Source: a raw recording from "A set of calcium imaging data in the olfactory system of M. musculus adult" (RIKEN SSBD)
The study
In vivo two-photon GCaMP imaging of the adult mouse olfactory system (sensory neurons, their axon terminals, mitral/tufted cells), comparing activity during nasal airflow and during odors at several dilutions.

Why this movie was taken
It is one trial of a concentration series in one mouse, with blank trials and valeraldehyde- and benzaldehyde-containing mixtures. Here the odor is a mixture containing valeraldehyde, 1:2700 (from the file label; proportions unknown). The mouse is tracheotomized and artificially sniffed, about one cycle per 0.6 s (inferred). GCaMP3 reports calcium in mitral/tufted cells of the olfactory bulb, probably dendrites in glomeruli (inferred). Both panels show the same 509 x 24 µm strip. Top: fluorescence, gray, lightly smoothed. Bottom: dF/F against the mean of 48-53 s, 4 µm blur: black no change, red +30%, yellow +80%, white +150% or more, blue -25%, cyan -50%. 207 frames, 0.106 s apart, each the mean of 3 scans, cover 48.0-69.8 s of a 73 s recording. Stimulus times were not recorded; odor onset near 55 s is inferred from sampled trials of the series. There is no motion or bleaching correction, so tissue shifts can look like signal.

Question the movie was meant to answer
Does calcium in the strip change during the odor period at this dilution, and if so where, when and in which direction?

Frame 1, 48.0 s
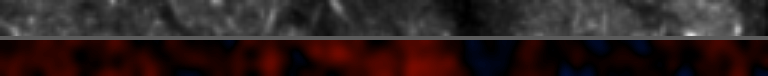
Mitral and tufted cells, the output neurons of the olfactory bulb, are being watched through GCaMP3, which brightens when calcium rises in them. Each typically sends one apical dendrite into a glomerulus, where it receives glutamate from the axons of sensory neurons that share one odorant receptor. Periglomerular and granule cells inhibit the output neurons, so an odor can raise calcium in some glomeruli and lower it in others. Airflow alone can also drive them, since sensory neurons respond to air pressure in other work [PMC8007577]; here artificial sniffing sets that rhythm. The experiment asks which parts of this strip a dilute valeraldehyde-containing mixture will excite or suppress.

At present the cells are probably in their pre-odor, sniff-driven state. Fine bright threads and mottled patches fit labelled dendrites in neuropil, probably of several glomeruli, and the dark gap between two brighter territories may be a glomerular border or a vessel. Calcium sits slightly above the baseline mean, by about 10-15% at most, mainly in the patch bordering that gap, and near baseline beyond it. This could be one phase of the sniff cycle or spontaneous firing, but a single frame cannot separate these from noise or slight tissue shift.

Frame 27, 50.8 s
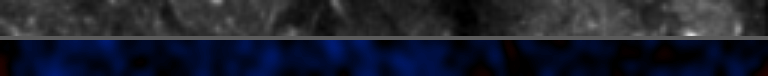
The mitral/tufted cells follow a steady pre-odor rhythm, with no lasting change in calcium. GCaMP3 signal peaks across most dendrites about every 0.6 s, at 48.6, 49.2, 49.8 and 50.4 s, and dips slightly below baseline between, as at 50.8 s; averaged over a territory it stays within roughly 12% either way. This period matches the artificial sniff, so airflow probably drives it, and the raised calcium at 48.0 s was one peak of this rhythm, not a steady difference between territories.

The two sides of the dark gap are not fully in step. Neuropil beyond the gap trails the patch on the near side by roughly 0.1 s: it is still raised at 49.4 s and 49.9 s when the near side is already falling. Separate glomeruli receiving differently timed sensory input could do this, whereas one shared tissue movement would not give such a lag. The mouse breathes through its trachea, so its lungs need not follow the sniff clock either. An odor response must outlast or exceed these swings.

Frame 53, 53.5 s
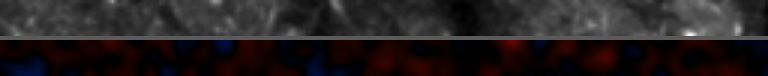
The mitral/tufted cells keep to the same rhythm, with no sustained activation or suppression before the inferred odor onset. GCaMP3 signal on the threaded side of the gap peaks near 51.0, 51.6, 52.2, 52.8 and 53.4 s, one peak per 0.6 s sniff, and its swings stay within about 10% of baseline.

The lag between territories recurs: neuropil beyond the gap is still slightly raised at 51.2 s when the near side has dipped, and still low at 52.1 s when the near side has risen. The territories therefore share one clock at slightly different phases, probably because their glomeruli receive airflow-driven input with different timing. Uneven movement in depth remains possible.

One thread in the neuropil beyond the gap brightens by itself, to about 14% at 52.8 s, and stays raised until 53.0 s while its surroundings follow the sniff cycle. It is probably the dendrite of a single cell that fired extra spikes, which shows that individual cells can depart from the common rhythm.

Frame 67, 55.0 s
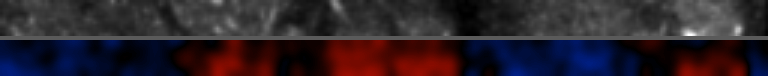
The mitral/tufted cells have probably begun to respond to the odor, because calcium now changes in separate territories instead of swinging across the strip. From a trough at 54.9 s, GCaMP3 signal rises by 55.0 s to about 8% in the thread-rich neuropil, 13% in the patch bordering the dark gap and 6% in the bright territory near the far end, locally up to 20%. These edges fit glomerular borders, as expected if receptors for the mixture's components feed only some glomeruli. The opposite end usually rises with them but stays about 5% low. Neuropil just beyond the gap is about 7% low, but it normally lags and the dip is no deeper than earlier ones, so suppression is unproven.

Before this, the whole strip went through two more ordinary cycles, with peaks near 54.0 and 54.6 s. The new rise comes when the next sniff is due, so odor probably arrived with that inhalation. It barely exceeds the earlier swings and must grow or persist to count as a response.

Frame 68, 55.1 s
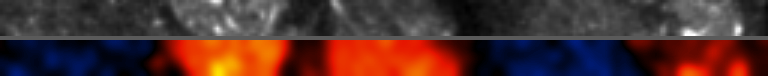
The odor is now very probably driving mitral/tufted cells in at least two glomeruli, because calcium there climbs far beyond every earlier swing. Within about 0.1 s, mean GCaMP3 signal in the thread-rich neuropil goes from about 8% to 47%, locally nearly 80%, and the patch bordering the dark gap goes from about 13% to 37%. The threads brighten in place while the band between these territories rises only weakly, which tissue movement would not easily produce. Rising together within sharp borders fits dendrites that share one glomerulus's sensory input; in other work, gap junctions and glutamate spillover also help synchronize them.

The thread-rich territory was no stronger than its neighbour at 55.0 s but now leads, perhaps because its receptor is more sensitive to the mixture. The far-end territory rises less, to about 19%, and patchily. Neuropil beyond the gap and at the opposite end stays slightly below baseline without deepening, so growing excitation has not yet brought stronger suppression.

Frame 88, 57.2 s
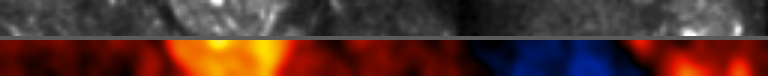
The odor response has peaked and begun to fade, at different rates in different glomeruli, and it pulses with the sniff. In the thread-rich glomerulus, mean GCaMP3 signal peaks near 109% at 55.7 s, 106% at 56.4 s and 95% at 56.9 s, sinking to about 70% between and 59% by 57.2 s. Its neighbour bordering the gap peaks at 58% at 55.7 s, but later peaks drop to about 48% and 35%, and its last trough is near 11%. Each inhalation probably renews the drive and calcium partly clears before the next. Stronger receptor input may sustain the first glomerulus, while inhibition or adaptation may cut short the second. The far-end territory peaks near 51%, most strongly in a few bright spots, perhaps particular dendrites.

The opposite end joins about one sniff later, reaching 22% at 55.8 s, so its early dip was not lasting suppression. In this mouse's blank trial, the opposite end and the gap-bordering patch also rise to about 30%, but the thread-rich and far-end territories hardly do. Something other than odor, such as altered airflow, may therefore drive part of the response in the first two.

Neuropil beyond the gap stays about 5-8% low with its own rhythm flattened, fitting weak inhibition.

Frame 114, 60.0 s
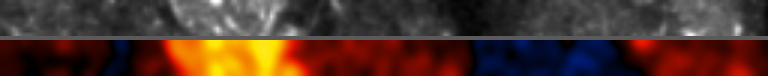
The strongest glomerulus is still driven at every sniff about 5 s after inferred onset, while its neighbours lose most of their response. Mean GCaMP3 signal in the thread-rich glomerulus peaks about every 0.6 s, from 91% at 57.5 s down to 68% at 59.9 s, with troughs sinking from 53% to 38%. The low at 57.2 s was therefore one trough, and the decline is a slow loss per sniff, as sensory adaptation or growing inhibition would produce.

The gap-bordering patch pulses in step but falls almost to baseline between peaks of 33%, declining to 18%. The far-end territory fades from peaks near 29% to 14%. Weaker receptor input could explain both.

Neuropil beyond the gap stays about 7-11% low and nearly stops pulsing. Losing both level and rhythm fits inhibition of its airflow-driven activity better than bleaching, though drift in depth remains possible. The blank trial shows a nearly equal dip, so the odor itself need not cause it.

A small rounded structure at the strong glomerulus's border brightens steadily from about 57.3 s to 65% by 60.0 s. It may be a juxtaglomerular cell body recruited slowly; in other work such cells cluster within about 20 µm of the glomerulus they serve [PMC3578271].

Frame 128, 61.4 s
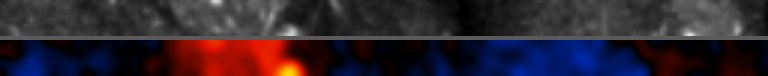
The strongest glomerulus keeps pulsing with the sniff and then begins to lose its odor response. Mean GCaMP3 signal there peaks at 62% at 60.5 s and 58% at 61.1 s, with troughs of 38% and 32% between, then falls to 22% by 61.4 s, below any trough since the response began. The slow decline could reflect adaptation or growing inhibition, while this last drop may be the first sign of odor leaving.

The gap-bordering patch pulses in step, from near zero to 15-20%. Neuropil beyond the gap hardly swings over the same cycles, so a tissue movement shared by the whole strip cannot be the main cause; calcium entering at each inhalation fits better.

The rounded border structure behaves differently, creeping from about 60% to 70-80% while the glomerulus fades. Roughly 11 µm across where the strip cuts it, it could be a tufted or other juxtaglomerular cell body with slow calcium handling, though drift into focus remains possible.

Neuropil beyond the gap stays about 10% low, neither deepening nor recovering, as expected while inhibition continues.

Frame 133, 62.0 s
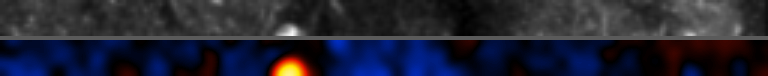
The strongest glomerulus has now lost its odor drive. GCaMP3 signal in its mitral/tufted dendrites falls steadily from about 22% at 61.4 s to baseline by 61.9 s and slightly below by 62.0 s. Unlike earlier troughs, this fall shows no rebound about 0.6 s after the 61.1 s peak, so the next sniff probably brought little odor. Odor removal is the simplest cause, and GCaMP3 decay is probably what shapes the fall, though inhibition could hasten it.

The rounded border structure moves the opposite way, from roughly 70% to above 100%. Slow calcium clearance cannot explain a continuing rise. It needs fresh calcium entry, perhaps in a separately firing juxtaglomerular cell, or drift in depth, since nearby threads stay in place.

The gap-bordering patch also misses its next peak and sinks to about 11% below baseline. It falls equally low at this moment in the blank trial, so the loss of whatever accompanied delivery may be enough to explain it. Neuropil beyond the gap recovers from about 11% to 3% low by 61.9 s, just as the excitation beside it collapses. Bleaching cannot do this, and lifting inhibition is the simplest reading.

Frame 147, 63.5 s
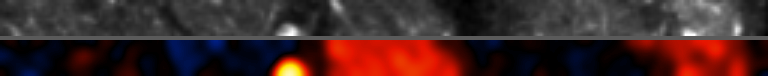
Mitral/tufted cells become active again after the odor response faded, firing with the sniffs. In the territory between the rounded structure and the dark gap, mean GCaMP3 signal goes from about 11% below baseline at 62.1 s to 16% above at 62.3 s, and then peaks at 27% at 62.9 s and 30% at 63.5 s, with troughs near zero and 7% between. The 0.6 s spacing is the sniff cycle, and the peaks are about three times the pre-odor ones. The far-end territory climbs with it, to about 20%, while the formerly strongest glomerulus only wavers slightly below baseline, which argues against shared tissue movement.

The dip at 62.0 s therefore lasted only a fraction of a second. Returning airflow alone is a weak explanation, because this territory stays below baseline at the same time in the blank trial. Lingering odor, an off-response or rebound from inhibition would each need the odor and fit better.

Neuropil beyond the gap returns to its small pre-odor rhythm around baseline, again lagging slightly. The rounded structure tops out near 110-125% at about 62.8 s without following the sniff-like swings, so it probably does not share its neighbour's input; drift into focus remains possible.

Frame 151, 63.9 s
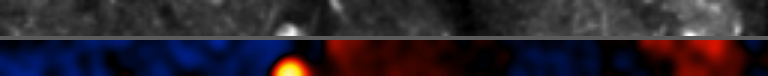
Mitral/tufted activity falls back after the 63.5 s peak, most strongly in the territory between the rounded structure and the dark gap. Mean GCaMP3 signal there holds near 30% through 63.6 s, weakens to 24% at 63.7 s and drops to about 7% by 63.9 s, staying higher only along its edge near the rounded structure.

This is probably the pause between sniffs, as excitation stops and calcium clears. The neuropil on the other side of the rounded structure also sinks, to about 7% low, and that beyond the gap goes from 5% up at 63.7 s to 3% low. Both fall by about as much as in an ordinary pre-odor cycle, so the common airflow rhythm can account for this shared part, with movement in depth a lesser possibility. The far-end territory drops from about 21% to 12% by 63.8 s and then levels off while the gap-bordering territory is still falling, so its input may be timed slightly earlier.

The rounded structure stays near 100-110%, still independent of its neighbours.

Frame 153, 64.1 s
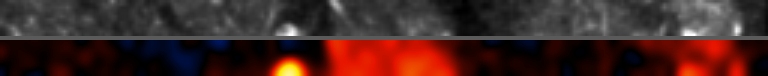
Sniff-linked drive returns to the mitral/tufted cells between the rounded structure and the dark gap, which supports reading the 63.9 s low as a pause between sniffs. GCaMP3 signal there climbs from about 10% to 20-25% at 64.0 s and 30-45% by 64.1 s, strongest toward the gap. This comes about 0.6 s after the 63.5 s peak, continuing the rhythm that began at 62.9 s. The rise stops sharply at the territory's edges, as expected if its dendrites share one glomerulus's input. Returning airflow drive, lingering odor or rebound could each supply it.

Neuropil on the other side of the rounded structure and beyond the gap only returns from about 10% low to near baseline, the latter mostly after 64.0 s. Weak airflow drive or tissue movement could explain this smaller shared rise, but movement alone would hardly favor one territory so strongly. The far-end territory strengthens to about 30-40%, mainly in bright spots. The rounded structure stays near 100% without joining the upswing.

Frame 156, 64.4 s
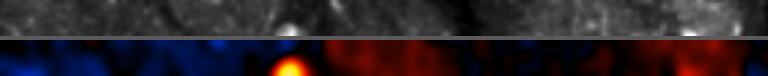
The mitral/tufted cells between the rounded structure and the dark gap enter another trough, probably the next pause between sniffs. Mean GCaMP3 signal there holds near 28% at 64.2 s, then falls to about 19% at 64.3 s and 9% at 64.4 s, roughly 0.5 s after the 63.9 s low.

Neuropil on the other side of the rounded structure drops at the same time, from near baseline to about 5% low. A shared component could therefore account for about a third of the territory's fall, and the ordinary airflow rhythm is enough to supply it. The remainder is slow enough to fit GCaMP3 decay as glomerular excitation stops, with no need for strong inhibition. The low stays above baseline, so some calcium is probably carried over from earlier cycles. Neuropil beyond the gap is still about 6% up at 64.3 s as its neighbour falls, keeping its usual lag.

The far-end territory fades from about 20% to 11%, starting a frame before the gap-bordering one, which supports slightly earlier input there. The rounded structure stays near 100%, still not following the cycle.

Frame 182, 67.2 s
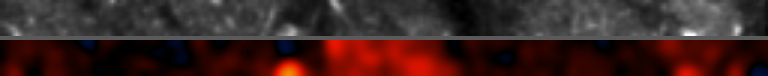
The rounded structure gradually loses its raised calcium, while the mitral/tufted cells between it and the dark gap are driven at every sniff. Its GCaMP3 signal eases from near 100% at 64.7 s to 90% at 65.4 s and 80% at 65.7 s, then to 50% by 67.2 s. A decline over more than 2 s, ignoring its neighbours' swings, fits calcium clearance after a late bout of firing in one cell or thick dendrite. Drift out of focus could look the same.

The neighbouring territory goes through five 0.6 s cycles, peaking at about 28% at 64.7 s and then at 20-24% at 65.4, 65.9, 66.5 and 67.2 s, with troughs of 2-6%. Calcium clears almost fully each time, so fresh drive must raise it again, perhaps lingering odor or an aftereffect of it, because the blank trial shows no comparable activity here.

Neuropil beyond the gap now swings slightly above baseline, to about 12%, peaking roughly 0.1 s after its neighbour; one thread within it reaches about 18%. The far-end territory reaches 19% by 65.8 s, a frame before the gap-bordering peak, again fitting earlier input. Neuropil on the rounded structure's other side only wavers around baseline.

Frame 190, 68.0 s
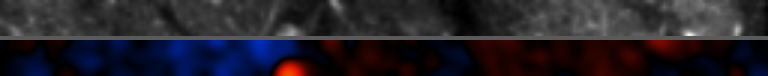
Mitral/tufted cells between the rounded structure and the dark gap still follow the sniff rhythm, each peak only slightly lower than the last. Mean GCaMP3 signal there falls from about 20% at 67.2 s to baseline at 67.5 s, returns to 18% by 67.7 s and drops to about 2% by 68.0 s. With the odor response long gone, airflow probably supplies part of the drive, though these swings are still larger than before the odor, so lingering odor or raised excitability remains possible.

Neuropil beyond the gap peaks about 0.1-0.2 s later, at 67.3 and 67.9 s, and stays low at 67.6 s while its neighbour recovers. This repeated lag supports different input timing between glomeruli, which rigid tissue movement would not explain.

Neuropil on the rounded structure's other side sinks to about 8-9% low in both troughs. Its late signal drifts down by a few percent in the blank trial too, so bleaching or slow drift probably adds to the sniff rhythm, and inhibition is not needed. The rounded structure eases to about 40%.

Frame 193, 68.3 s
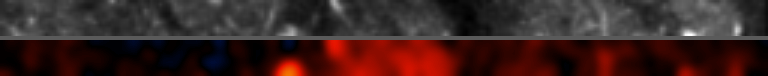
Another sniff probably drives the mitral/tufted cells between the rounded structure and the dark gap, extending the rhythm of the last notes. GCaMP3 signal there stays near baseline through 68.1 s, jumps to about 13% at 68.2 s and reaches 21% by 68.3 s, about 0.6 s after the 67.7 s peak. The whole territory rises together and stops at its borders, as expected if its dendrites share one glomerulus's input.

Neuropil beyond the gap is still at baseline at 68.2 s and rises, to only about 7%, at 68.3 s. This further delay of roughly one frame strengthens the case for later, weaker input there. One thread within it brightens earlier and reaches 14%, perhaps a dendrite with its own timing.

Neuropil on the rounded structure's other side recovers from about 9% low to baseline, no more than in a pre-odor cycle, so the common airflow rhythm is probably part of the rise. The rounded structure ticks up to 45-50%, too small and brief a change to mean that its decline has stopped.

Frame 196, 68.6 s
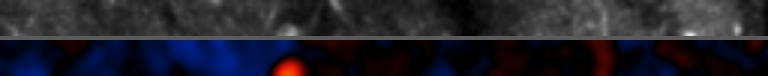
The mitral/tufted cells between the rounded structure and the dark gap pass into another pause between sniffs, about 0.6 s after the 68.0 s low. GCaMP3 signal there eases from about 21% to 16% at 68.4 s and 8% at 68.5 s, then reaches baseline by 68.6 s. This gradual fall fits calcium clearance once sensory drive stops.

Neuropil beyond the gap keeps rising to about 10% at 68.4 s while its neighbour already falls, and is near 7% at 68.5 s before dropping. This again supports later, weaker input there. One thread outlasts its surroundings at roughly 8-16%, probably a dendrite with its own drive or slower clearance. The far-end territory fades sooner, from 68.4 s. Such different timings argue against one tissue movement causing the whole fall.

The formerly odor-driven glomerulus sinks to about 9% low, as in earlier troughs; inhibition remains unproven. The rounded structure slips from about 47% to 40%, so its slow decline continues.

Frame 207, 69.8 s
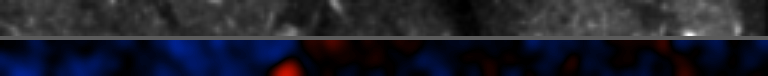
The mitral/tufted cells between the rounded structure and the dark gap go through two more probable sniff cycles. Their GCaMP3 signal peaks at about 18% at 68.9 s and again at 69.5 s, with lows near baseline at 69.3 and 69.8 s, so calcium clears almost fully each time. Neuropil beyond the gap peaks at 69.1 s as this territory fades, then is slightly low at 69.4 s as it recovers, again fitting later input there. The bright thread within it fades from 17% to baseline.

The formerly odor-driven glomerulus reaches baseline at 69.0 s and dips to about 8% low in between, so its lows are neither fixed suppression nor bleaching alone. A similar downward drift of a few percent appears in the blank trial. The rounded structure resumes its decline, to roughly 25%, with small flicker that noise or movement could supply.

The recording therefore shows strong, local excitation during the inferred odor period, then weaker sniff-locked activity, chiefly in the gap-bordering territory, which had also responded to the odor. Neuropil beyond the gap was reversibly low during the response, but its cause, and whether it needs the odor, remain unproven.

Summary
Mitral and tufted cells collect receptor-specific sensory input in glomeruli, so an odor should excite them in patches, while airflow can add a sniff-locked rhythm. From 48.0 to 54.9 s their calcium rose and fell about every 0.6 s, within roughly 12% of baseline. From 55.0 s, calcium rose within two sharply bounded territories, probably glomeruli, and more patchily at the far end, pulsing with each sniff. The thread-rich glomerulus peaked at about 109% at 55.7 s, still reached 58% at 61.1 s and returned to baseline by 61.9 s. The gap-bordering glomerulus peaked near 58% and faded within a few sniffs. From 62.3 s it became active again, to about 30%, weakening to 18% by 69.5 s. A rounded structure brightened slowly from about 57 s, topped out near 110-125% at about 62.8 s, then declined.

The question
Calcium clearly rises during the inferred odor period: the 55.1 s frame shows two bounded territories exceeding every earlier swing and a weaker far-end response, and the strongest persists about 6 s. In this mouse's blank trial the thread-rich territory does not respond and the far end reaches only 10%, so their rise probably needs the odor. The gap-bordering patch and the opposite end rise to about 30% in the blank, so part of their response need not be odor. Neuropil beyond the gap fell about 5-11%, lost most of its rhythm and recovered as excitation ended. That fits inhibition and not bleaching, but the blank shows a nearly equal dip, so odor-evoked suppression is unproven. Similar responses at 1:900 and 1:8100 support the excitation, but without stimulus times, and with one trial per dilution examined, neither the effective component nor dose dependence is established.

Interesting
1. The gap-bordering glomerulus became strongly rhythmic after the strongest one fell silent. It does so at 1:900 and 1:8100 too, but stays below baseline in the blank, so simple return of airflow is unlikely. Lingering odor, an off-response or release from inhibition remain. I am sure of the rhythm, unsure of its cause. Measuring odor concentration in the nose and blocking local inhibition would separate these.

2. The rounded structure kept brightening as the adjacent glomerulus went quiet, then faded over seconds. A similar time course at 1:8100, and a much weaker one in the blank, make chance focal drift unlikely. It may be a tufted or other juxtaglomerular cell body firing late; confidence is moderate for late activity, low for identity. A calcium-insensitive second label and volume imaging would test it.

3. Neuropil beyond the gap lagged its neighbour by roughly 0.1 s, before the odor as well as after it, and in all five trials compared the pre-odor lag was similar. Sideways tissue shift stayed below about 0.3 µm, and one shared movement cannot produce a lag, so differently timed sniff input is likely. Confidence is moderate, as frames average three scans and movement in depth was not measured. Faster imaging aligned to sniff phase, alongside axon-terminal imaging, could show whether the delay begins in sensory input.

